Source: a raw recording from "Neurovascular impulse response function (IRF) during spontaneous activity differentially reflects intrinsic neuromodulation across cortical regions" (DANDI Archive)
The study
The authors use widefield imaging of dorsal cortex in awake, head-fixed mice to test whether the coupling between spontaneous neuronal activity and haemodynamics depends on neuromodulation (norepinephrine or acetylcholine). Pupil, whisking and body movement track arousal.

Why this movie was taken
It is one of many resting-state recordings, not chosen for its content; no stimulus is given. The female Thy1-jRGECO1a mouse has a one-sided window and an implanted electrode array whose edges may show. Anterior is up, but the picture may be rotated or mirrored. Left: neuronal calcium (jRGECO1a). Middle: acetylcholine (GRAB-ACh). Right: total haemoglobin (blood volume; dilating vessels brighten). Each panel shows change from each pixel's clip median; brighter is more. Single cells are not resolved. The calcium ring is a fixed feature; vessel artefacts can remain. The clip is 54 s of a 10 Hz recording, 181 frames 0.3 s apart; in the middle and right panels every second frame is interpolated. Motion and bleaching were not corrected in making the clip. Scale not recorded. Whisking rises at about 28-38 s and 40-44 s, body movement at about 30-36 s and 40-44 s; the pupil is widest at 30-32 s (84% against a median of 79%). Whether any drug was given is not stated.

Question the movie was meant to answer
How do calcium, acetylcholine and blood volume vary across the cortex during spontaneous activity, and how do they relate to each other and to arousal?

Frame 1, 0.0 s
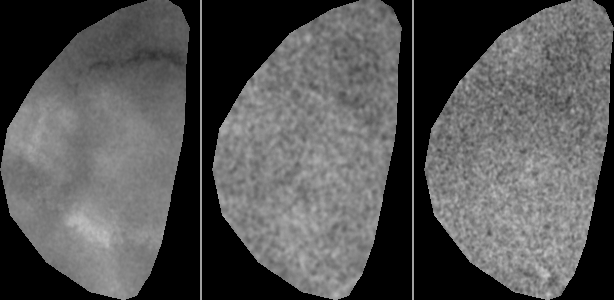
The dorsal cortex here sits in quiet wakefulness, before the listed bouts of whisking and movement, with its activity spontaneous and local. Thy1-driven jRGECO1a reports calcium in excitatory pyramidal neurons, pooling spikes, dendrites and neuropil. GRAB-ACh reports extracellular acetylcholine, known from other work to come largely from basal forebrain axons whose activity tracks pupil size and whisking (PMC10238096). Total haemoglobin reports blood volume: active neurons, interneurons and astrocytes normally signal arterioles to dilate, so blood volume follows calcium by about a second or so, while neuromodulators can also act on vessels directly or change that coupling. The recording asks how tightly the three signals track one another as arousal varies.

Calcium is already patchy. Posterior cortex, probably visual or parietal association, is the most active, a lateral population, perhaps somatosensory, is more weakly raised, and anterior cortex is below its median. The fixed calcium ring sharpens the posterior activity into an oblique band, and a similar fixed line probably exaggerates the low anterior calcium. Acetylcholine shows no matching hotspot and is only slightly lower anteromedially, suggesting no strong local release. Blood volume is modestly higher posteriorly than anteriorly, without a focus at the active band. One frame cannot show whether this gradient reflects earlier activity.

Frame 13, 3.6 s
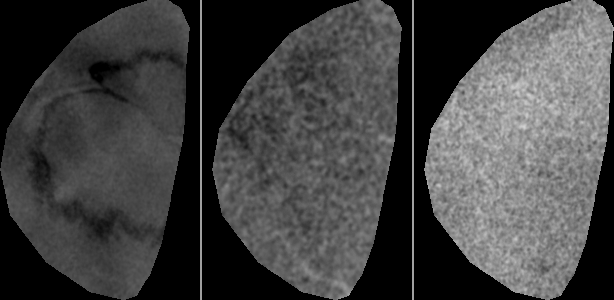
Lateral and posterior pyramidal networks fire alternating bursts within a second, and blood volume follows. Calcium rises centrally at 0.3 s, surges laterally at 0.6 s, probably in somatosensory cortex, jumps to posterior, probably visual, cortex at 0.9 s, and alternates once more at 1.2 and 1.5 s. Lateral cortex stays active through 2.1 s while medial cortex falls below its median. Anterolateral cortex is active at 2.7-3.0 s before calcium falls below its median almost everywhere at 3.6 s, suggesting a shared pause in spiking, perhaps from inhibition or withdrawn thalamic drive.

Branching posterolateral vessels, probably arterioles, brighten by 1.2 s, are clearest at 1.8-2.4 s, and have faded into the surrounding tissue by 3.6 s. Blood volume across the cortex peaks at 2.4 s and has halved by 3.6 s. This roughly 1-1.5 s lag fits neurovascular coupling and explains why blood volume is still raised over quiet neurons.

Acetylcholine drops broadly by 1.8 s, recovers anteriorly at 3.0 s, then falls again with the calcium pause. Cholinergic tone may be dipping, but dark vessel-like lines suggest that haemoglobin absorption contributes.

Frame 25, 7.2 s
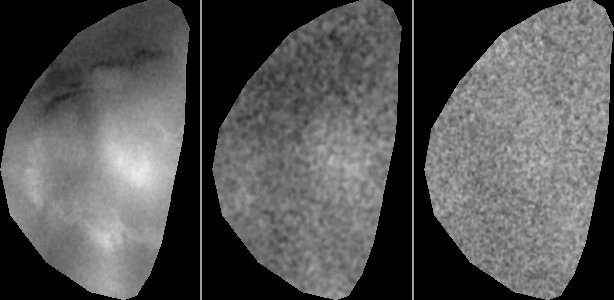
Spontaneous pyramidal activity now alternates between networks, with no listed whisking or movement. Calcium first rises anterolaterally at 3.9-4.2 s while posterior, probably visual, cortex falls, deepest at 4.8 s as a central strip stays active. A compact anterolateral focus fires at 5.7-6.0 s, then fades as posterior cortex activates at 6.6 s and a medial population, perhaps parietal or limb somatosensory, rises at 7.2 s. Corticocortical or shared thalamic drive could produce this handover; separate events in sequence would look similar.

Acetylcholine closely mirrors the calcium pattern in the same frames: low posteriorly at 4.2-4.8 s, raised medially at 7.2 s. Regional cholinergic release accompanying activity is possible, though optical crosstalk could contribute. Blood volume lacks this pattern, making haemoglobin absorption a less complete explanation here.

Blood volume has declined from its 2.4 s high to its median by 4.5-4.8 s, about 1.2 s after the calcium pause, as coupling would predict. It is slightly lower posteriorly at 6.0 s, about 1.2 s after the posterior calcium trough, and shows only a faint medial rise by 7.2 s.

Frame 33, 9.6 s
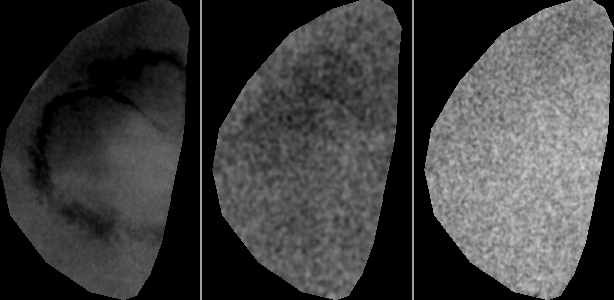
Posterior pyramidal networks, probably visual, fire a burst as strong as the first one at 0.9 s and are soon suppressed, and blood volume then rises. Calcium surges posteriorly at 7.5 s while the medial population is still active, but is below median there by 8.1 s as a lateral-central patch, probably somatosensory, activates. Anterior cortex flashes at 7.8 s over a silenced lateral patch. Smaller lateral and posterior foci at 8.4 s give way to strong medial activity, which peaks at 9.0 s. At 9.6 s calcium drops almost everywhere, least medially, resembling the earlier shared pause; the fixed ring exaggerates its sharp edge. A fall within 0.3 s is too fast to be caused by rising haemoglobin absorption.

Blood volume is nearly even at 7.2-7.5 s, rises centrally and medially by 8.4 s, and is highest over medial cortex at 9.6 s, while calcium is low. This 1-2 s delay fits neurovascular coupling, pooled over neighbouring bursts.

Acetylcholine loses its medial rise by 8.1 s, regains it with the medial calcium burst at 9.0 s, and ends low, most of all centrally and anteriorly, in the pause. The match favours local release or crosstalk. Interpolation at 7.5 s prevents testing either against the posterior burst.

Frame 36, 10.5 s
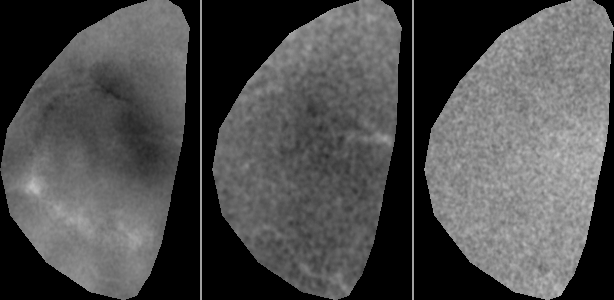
The pause ends in lateral cortex, probably somatosensory, where pyramidal neurons fire a brief burst along the anterolateral margin at 9.9 s while medial and posterior cortex stay suppressed. The burst is gone by 10.2 s, leaving a compact anterolateral focus. Posterior, probably visual, cortex recovers only at 10.5 s, with small foci along its border, as a centromedial strip stays low. Staggered recovery suggests networks leave the pause separately, perhaps through regional thalamocortical drive, rather than by one shared release.

Blood volume shows no lateral response by 10.5 s. Only 0.6 s has passed, so coupling would predict one over the next second or so, but the burst is small against the cortex-wide calcium deficit around it. The lingering medial elevation instead fits the medial activity at 8.7-9.3 s, while the wider rise is easing.

Acetylcholine dips deeply over centromedial cortex by 10.2 s, where calcium is also lowest, and stays less low anterolaterally beside the calcium focus. The burst at 9.9 s falls on an interpolated frame, so its acetylcholine cannot be judged. The thin bright medial and posterior lines are vessel-like, so haemoglobin or slight motion probably contributes.

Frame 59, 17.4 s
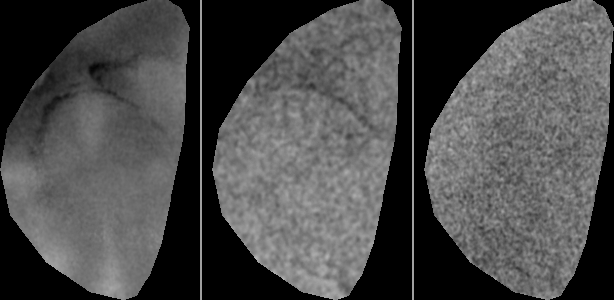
Pyramidal networks keep trading brief activity without listed movement, but calcium averages below its median and blood volume drifts down with it. Calcium peaks along posterior, probably visual, cortex at 11.7 s, falls below median there at 12.3-12.9 s, and flares there again at 13.2 s. Anterolateral and posterior cortex are active at 13.8 s, an anterior-central focus at 15.0 s, and separate lateral, medial and posterior populations together at 16.2 s, with lateral and medial foci again at 16.8 s. By 17.4 s activity is more even, but low anteriorly. The 16.2 s co-activation could reflect shared thalamic or long-range cortical drive.

Blood volume falls below its median by 11.4-12.0 s, about 1.5-2 s after the broad calcium pause, recovers briefly at 12.6 s, and is lowest at 16.2 s, after 2 s of mostly low calcium. The missing response to the small 9.9 s burst is therefore expected: vessels seem to follow the summed activity, not each flare. By 17.4 s volume is recovering, still lowest centrally.

Acetylcholine follows the calcium pattern closely: raised posteriorly with the 13.2 s flare, anterior-centrally at 15.0 s, medially at 16.2-16.8 s, and lower anteriorly at 17.4 s. Regional release or crosstalk could explain this, and the shared arc at 17.4 s shows an optical contribution.

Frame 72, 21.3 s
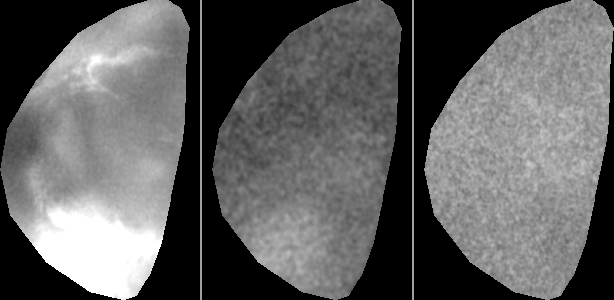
Pyramidal activity passes between central, lateral and posterior networks, ending in a very strong posterior burst, still with no listed movement. Calcium rises anterolaterally at 18.0 s, posteriorly at 18.3 s, then across centromedial, perhaps parietal or limb somatosensory, cortex at 18.6 s as posterior cortex is suppressed. Lateral and medial populations fire together at 19.5 s, central cortex at 20.1-20.4 s, and the anterolateral margin surges at 20.7 s while posterior calcium is low. At 21.0 s the posterior, probably visual, population erupts, and by 21.3 s it saturates the display, with anterior cortex joining. Release from inhibition or synchronous thalamic drive could produce so abrupt a switch.

Blood volume recovers from its low by 18.6-19.2 s and is raised over centromedial cortex at 20.1-21.0 s, 1-2 s after the central and medial bursts, as neurovascular coupling predicts. It has no posterior focus yet; one should follow within a second or two.

Acetylcholine rises with central calcium at 18.6 and 20.4 s and forms a posterior focus at 21.0 s, at the same moment as the burst there. So tight a match in place and time could be local release, crosstalk or both; the 21.3 s acetylcholine frame is interpolated and cannot separate them.

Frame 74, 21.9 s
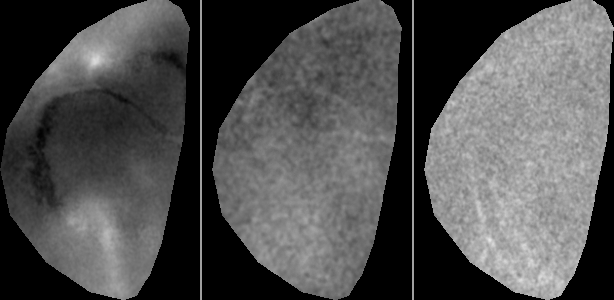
The posterior burst ends after about 0.6 s, and activity passes to smaller networks before much of cortex falls quiet. By 21.6 s the posterior, probably visual, population has shrunk to a small oblique focus while a medial population, perhaps parietal, and the anterolateral rim rise. By 21.9 s calcium is low across central and lateral cortex, sparing an anterolateral focus and a curved posterior strip; the fixed ring sharpens this edge. Feedback inhibition or lost thalamic drive could end firing so abruptly, though a fall from nearly 10% to under 3% within 0.3 s is fast for jRGECO1a, so a brief artefact cannot be excluded.

Blood volume begins to show the predicted posterior response: a thin posterolateral vessel, probably an arteriole, brightens by 21.9 s, as after the first bursts. Interpolation blurs its onset.

Acetylcholine loses its strong posterior focus by 21.6 s, together with the calcium burst, and keeps a faint medial rise where calcium is now highest. Its mild posterior elevation at 21.9 s is interpolated, so it says nothing about the calcium pattern of that instant. Release cleared this quickly would need fast cholinesterase action; crosstalk would also end with the burst.

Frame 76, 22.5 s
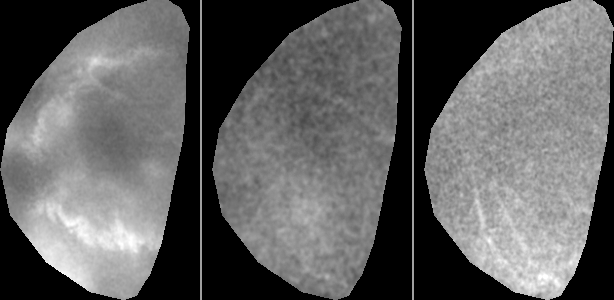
The predicted vascular response to the 21.3 s posterior burst is now clear, while the pyramidal networks have already left their partial quiet. Two posterolateral vessels, probably arterioles, and the posterior pole brighten by 22.2 s and persist at 22.5 s, about 1 s after the burst, with blood volume lower centrally. This local, delayed filling fits neurovascular coupling and dilation of arterioles feeding probable visual cortex.

Calcium recovers in stages. Lateral, probably somatosensory, and posterior populations rise by 22.2 s as anterior cortex falls; anterior calcium rebounds by 22.5 s and the posterior population fires a second strong burst, leaving a central region and a small lateral patch low. The fixed ring exaggerates the arc-shaped edges. Separate thalamocortical drives could explain this staggered return, as after the 9.6 s pause.

Acetylcholine is low anteriorly and raised posteriorly and, more weakly, laterally at 22.2 s, closely following calcium in that frame. Regional release or crosstalk could explain the match. The 22.5 s frame is interpolated, so it cannot show whether acetylcholine follows the second posterior burst.

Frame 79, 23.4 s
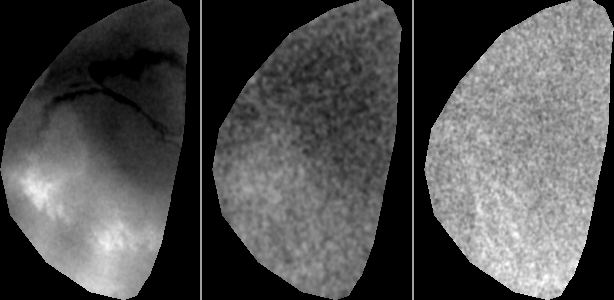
The cortex splits into an active posterolateral half and a silenced anteromedial half. Calcium falls anteriorly and centrally by 22.8 s as a posterior, probably visual, population stays active. Lateral, probably somatosensory, pyramidal neurons fire broadly at 23.1 s as central calcium partly rebounds. By 23.4 s activity contracts to a lateral and a posteromedial focus, while anterior, perhaps motor, and medial cortex drop well below median. Lost thalamocortical drive or local inhibition could cause this regional down-state. The anterior lines flip from bright to dark with calcium, again suggesting fixed high-gain features.

The posterior vascular response is sustained: the posterolateral vessels ease only slightly by 23.4 s and the posterior pole stays high, while lateral and central tissue gains a little. Continued posterior firing would keep these arterioles dilated, and filling of smaller vessels around them would lessen their contrast. Anterior blood volume stays mildly raised over silent neurons, plausibly a delayed effect of the 22.5 s activity.

Acetylcholine becomes low anteromedially and higher posterolaterally at 23.4 s, matching calcium's gradient without its sharp foci. Regional release is possible, but crosstalk remains viable.

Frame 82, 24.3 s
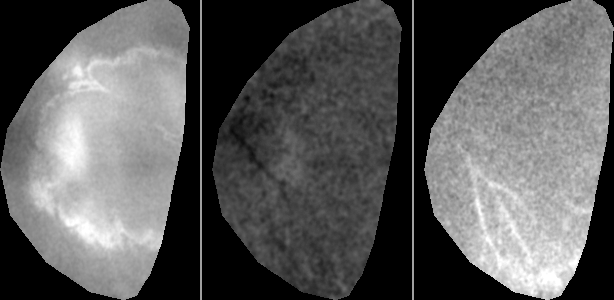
A compact lateral pyramidal population, perhaps barrel or other somatosensory cortex, fires through a near-global pause, and most of the cortex then rebounds together, while posterior vessels fill further. Calcium is high posteriorly and along the lateral rim at 23.7 s and drops across anterior, lateral and posterior cortex by 24.0 s, yet an oval lateral focus emerges and strengthens through 24.3 s. At 24.3 s central cortex peaks and anterior, lateral, medial and posterior cortex all rise within one frame. Shared thalamic or long-range cortical drive could release the networks together here, unlike the staggered recovery from 9.6 s; the fixed ring exaggerates the bright arc.

The posterolateral vessels, probably arterioles, brighten again by 24.0 s and stand out with the posterior pole at 24.3 s, 0.5-2 s after the strong posterior activity at 22.5 and 23.7 s. Anterior blood volume eases after its silence.

Acetylcholine falls broadly by 24.0 s, as it did when these vessels filled near 1.8 s. A thin dark line roughly along the vessel trunk implicates haemoglobin absorption, but the fall extends anteriorly, so cholinergic tone may also be dipping. A faint patch near the calcium oval at 24.0 s could be local release or crosstalk.

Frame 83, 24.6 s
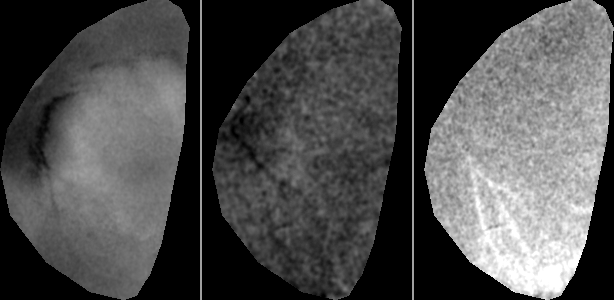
Pyramidal firing collapses around the lateral, anterior and posterior margins while blood volume keeps climbing. Within 0.3 s the lateral oval, perhaps barrel cortex, fades to a weak residue, the posterior, probably visual, focus disappears, and lateral cortex falls deepest; centromedial cortex is spared. Lost thalamocortical drive or feedback inhibition could end these bursts together, although the fixed ring exaggerates the dark arc. Haemoglobin absorption is an unlikely cause, because calcium is lowest laterally whereas blood volume is highest at the posterior pole.

Blood volume rises broadly, most at that pole, and tissue between the still-bright posterolateral vessels brightens too. This suggests filling is also reaching smaller vessels and capillaries, about 1-2 s after the posterior activity of 22.5-23.7 s.

Acetylcholine remains low across the cortex, lowest laterally and posteriorly and less low centrally, which again resembles calcium. The acetylcholine frame at 24.3 s is interpolated, so the rise and collapse of calcium around it cannot be compared with acetylcholine. The lateral dark line persists, so haemoglobin absorption may contribute to the dip.

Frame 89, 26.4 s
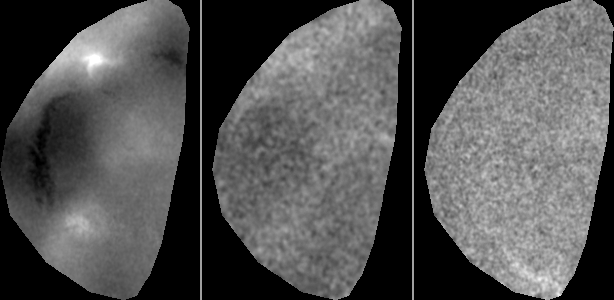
The pyramidal networks pass through another broad pause and leave it region by region, while the blood-volume response to the earlier posterior bursts ends. Calcium falls posteriorly by 24.9 s and almost everywhere by 25.2 s. Lateral, probably somatosensory, cortex rebounds at 25.5 s but is silenced again from 26.1 s, as an anterolateral population, perhaps motor or orofacial sensory, fires strongly at 26.4 s beside a small posterior focus. Lateral inhibition or separate thalamic drives could explain this opposition; no whisking or movement is listed yet.

Blood volume holds a posterior plateau at 24.6-25.2 s and peaks across the cortex at 25.2 s, about 1 s after the widespread calcium burst at 24.3 s. The posterolateral vessels fade by 25.8 s, and by 26.4 s only the posterior pole stays slightly raised. This decline, about 1 s after calcium fell, fits arterioles losing their dilating drive.

Acetylcholine recovers as blood volume falls and its dark lateral line disappears, strengthening the case that haemoglobin absorption deepened the dip. By 26.4 s it is higher anterolaterally and low laterally, like calcium, so regional release or crosstalk remains possible.

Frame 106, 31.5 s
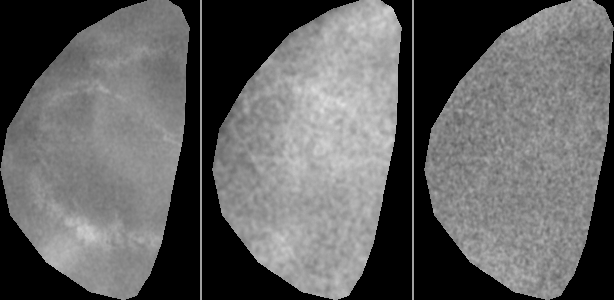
The cortex passes from quiet into an aroused state, and acetylcholine rises broadly a few seconds after whisking begins. First comes another widespread pause at 26.7 s. A compact anterolateral focus then returns at 27.0, 27.3 and 28.2 s over low lateral or posterior calcium, with a rim of lateral activity at 28.5 s. The opposition persists: at 29.1 s anterolateral and posterior foci flank silent lateral-central cortex, and lateral cortex is still suppressed at 29.4-29.7 s. From 30.0 s these contrasts shrink, and by 30.9-31.5 s calcium is modestly raised almost everywhere, with a posterior, probably visual, focus. Arousal seems to replace local alternation with activity shared across regions. The anterolateral focus is probably exaggerated by a fixed feature.

Acetylcholine is below median at 28.8-30.3 s, lowest at 30.0 s, near baseline at 30.6 s, then high, especially centrally and anteromedially, during movement and near peak pupil size. This fits basal forebrain release, although interpolation blurs the onset. Dark branching lines during the dip lack matching blood-volume increases, so motion or oxygenation changes may contribute.

Blood volume falls centrally by 28.2 s, after seconds of low calcium, and recovers by 30.0 s while calcium is still low. It then stays near its median as acetylcholine rises, so it follows neither simply.

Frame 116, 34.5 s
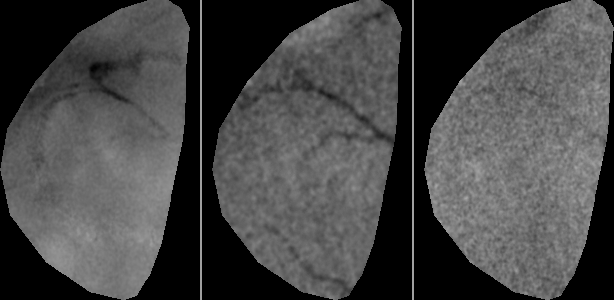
Arousal drives a surge of acetylcholine, most likely phasic release from basal forebrain axons, while blood volume falls just when active neurons should raise it. Pyramidal calcium jumps across the whole cortex at 31.8 s, strongest in medial, central and posterior areas, and stays high until 33.0 s; the fixed ring exaggerates its edges. It then falls posteriorly at 33.3-33.6 s and laterally at 33.9 s, before a lateral oval, perhaps barrel cortex, fires briefly at 34.2 s. Acetylcholine climbs to saturate anterior cortex and adjoining medial cortex at 33.0 s, about 1 s after the calcium jump and just after peak pupil size. By 34.5 s it is below median although movement is still listed, plausibly because release stops and cholinesterase clears it.

Blood volume drops anteriorly from 32.1 s, reaches its low across cortex at 33.6 s and largely recovers by 34.5 s. The quiet-state rule, volume rising about 1.2 s after calcium, is reversed here, suggesting arousal-related constriction, perhaps noradrenergic; the rebound could be delayed coupling to the calcium burst. Reduced haemoglobin absorption may enhance the acetylcholine peak but cannot explain it alone, because acetylcholine is already declining at the blood-volume low. Dark branching vessels in the late acetylcholine signal lack matching blood-volume increases, so motion or oxygenation changes probably contribute.

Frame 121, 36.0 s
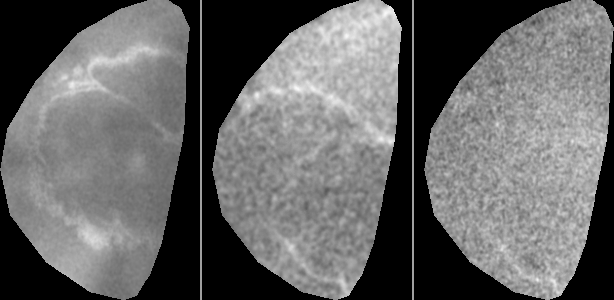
Near the end of the movement bout, acetylcholine and blood volume swing in opposite directions while active pyramidal networks shift from central to peripheral cortex. A compact lateral-central focus, perhaps whisker or limb somatosensory, and centromedial cortex are active at 34.8-35.4 s, with posterolateral foci at 35.1 s. By 35.7 s anterior and lateral calcium rises as the centre falls, and a posterior, probably visual, focus joins at 36.0 s. Sensory feedback from movement could drive the central activity.

Blood volume climbs to a broad, centromedially strongest high around 35.4 s, then falls by 36.0 s. Delayed coupling to the 32-33 s activity or rebound from constriction could explain the rise.

Acetylcholine is deeply low across cortex at 34.8 s, most of all anteriorly, recovers, and is high anteriorly at 36.0 s while blood volume is still raised. Renewed release is possible, but the vessels flip from dark to bright and one sharply borders the rise, suggesting haemoglobin or motion contributes. The undershoot precedes the blood-volume high by about 0.6 s, so absorption alone would not place the two at these times.

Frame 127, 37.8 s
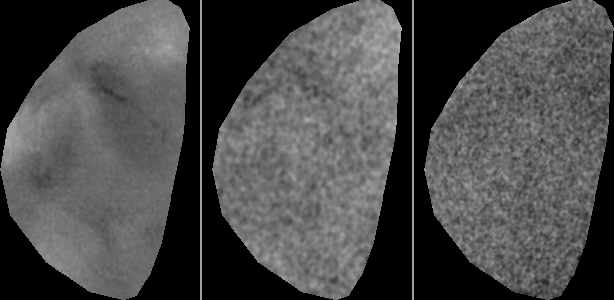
As movement ends but whisking continues, acetylcholine surges a second time and blood volume falls. Acetylcholine rises anteriorly first, nearly saturates there at 36.6 s, evens out across cortex by 37.2 s and is back near median by 37.8 s. Blood volume falls across cortex to its low at 37.2 s, then only partly recovers. As with the 33.0 s surge, the blood-volume low follows the acetylcholine peak by about 0.6 s, suggesting a recurring arousal-linked cycle. Acetylcholine falls while blood volume is still low, so lost absorption alone cannot explain it; phasic release remains plausible, though the sharply bright vessel shows contamination.

Pyramidal calcium is raised across the whole cortex through 36.0-36.9 s, together with the acetylcholine surge. Within that rise the posterior, probably visual, population peaks at 36.3 s, medial and anterior cortex at 36.6-36.9 s, a lateral, perhaps barrel, population at 36.9-37.2 s, and anterior cortex flashes at 37.5 s as a posterior patch is suppressed; a fixed feature exaggerates the flash. No posterior filling follows within 1.5 s. The posterior peak is only about a third of the 21.3 s burst, so a weaker response is expected, but an outright fall fits constriction, perhaps noradrenergic, overriding local coupling.

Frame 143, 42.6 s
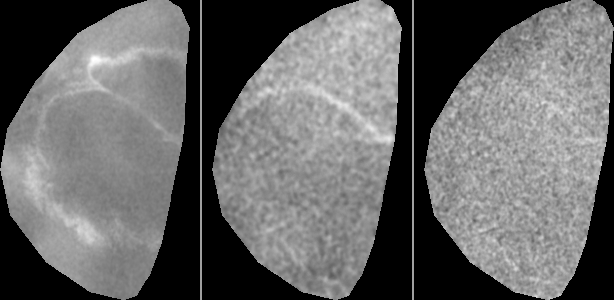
A second arousal bout begins as lateral pyramidal cortex fires a strong burst. After lateral suppression at 38.1 and 38.7 s, calcium fills a broad lateral territory, probably barrel or other somatosensory cortex, at 40.2 s, just as whisking and movement resume, and an even stronger anterolateral burst follows at 40.8 s beside a posterior focus. Whisker or body feedback could drive them, though spontaneous bursts have arisen here too. Activity then shifts medially and posteriorly by 41.7 s and rises across the cortex by 42.6 s, most at its periphery; the fixed ring exaggerates the latter.

Acetylcholine shows a lateral patch matching the 40.2 s burst and a weaker anterolateral one at 40.8 s, in keeping with local release or crosstalk, then rises anteriorly by 42.6 s, plausibly renewed arousal-linked release.

Blood volume climbs from 41.1 s to a broad high at 42.0-42.6 s, 1-2 s after the lateral bursts and so compatible with neurovascular coupling, yet not confined to their territory. As at 36.0 s, acetylcholine starts to rise while blood volume is still high. The oblique anterior line now aligns across all three signals, indicating a vessel, probably displaced by movement.

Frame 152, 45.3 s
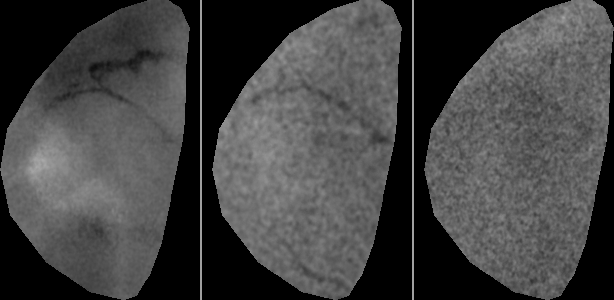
A third acetylcholine surge crests and collapses as the second movement bout ends, with blood volume falling behind it. Acetylcholine peaks at 43.2 s, highest anteriorly, stays high across cortex through 43.8 s, then declines and is low anteromedially by 45.0 s. Phasic basal forebrain release followed by cholinesterase clearance fits. Blood volume reaches its low at 44.4-45.0 s and recovers first anteriorly, so acetylcholine falls while volume is still low, and lost absorption cannot explain the whole surge. Arousal-linked constriction, perhaps noradrenergic, could drive the volume drop. The lag from acetylcholine peak to volume low is about 1.2 s, longer than in the first two surges. The anterior vessel turns from bright to dark in the acetylcholine signal, so contamination persists.

Pyramidal calcium rises across the whole cortex to a peak at 43.2 s with the surge, strongest anterolaterally, then condenses into lateral, probably somatosensory, and small medial foci at 43.5-43.8 s. Lateral cortex is low at 44.1-44.4 s, a compact anterolateral focus fires at 44.7 s, and lateral calcium rebounds by 45.0-45.3 s as anterior calcium drops. Acetylcholine is also relatively higher laterally at 45.0 s, compatible with local release or crosstalk.

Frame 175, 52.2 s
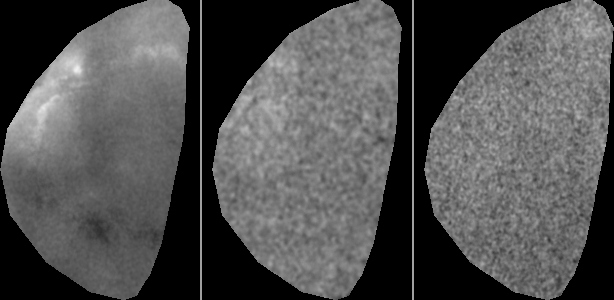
With no listed whisking or movement, the cortex returns to quiet wakefulness, and pyramidal networks again trade local activity without a broad acetylcholine surge. Posterior and anterolateral populations fire at 45.9 s, and lateral, probably somatosensory, cortex is low at 46.5 s. At 47.4 s a strong burst fills lateral and anterolateral cortex, and it recurs more weakly at 48.3 and 49.2 s with brief lulls at 48.0 and 48.6 s. A posterolateral focus fires at 51.0 s beside silenced anterolateral cortex, lateral cortex at 51.3 s, and by 52.2 s activity has moved to the anterolateral margin. Lateral inhibition or alternating thalamic drive could explain this opposition; the fixed bright lines exaggerate the last burst.

Acetylcholine varies only modestly, rising laterally with the 47.4 s burst, weakly across the cortex and most centrally at 51.0 s, and anterolaterally at 52.2 s. These overlap calcium in frames that are not interpolated, so local release or crosstalk remains possible.

Blood volume is nearly recovered by 46.5 s and highest anteriorly at 48.0-48.6 s, about 1 s after the anterior part of the 47.4 s burst. Delayed coupling fits, but so does rebound after arousal. Lateral volume rises little after the burst, and no clear filling follows the 51.0 s focus within 1.2 s, so coupling looks weaker than before arousal.

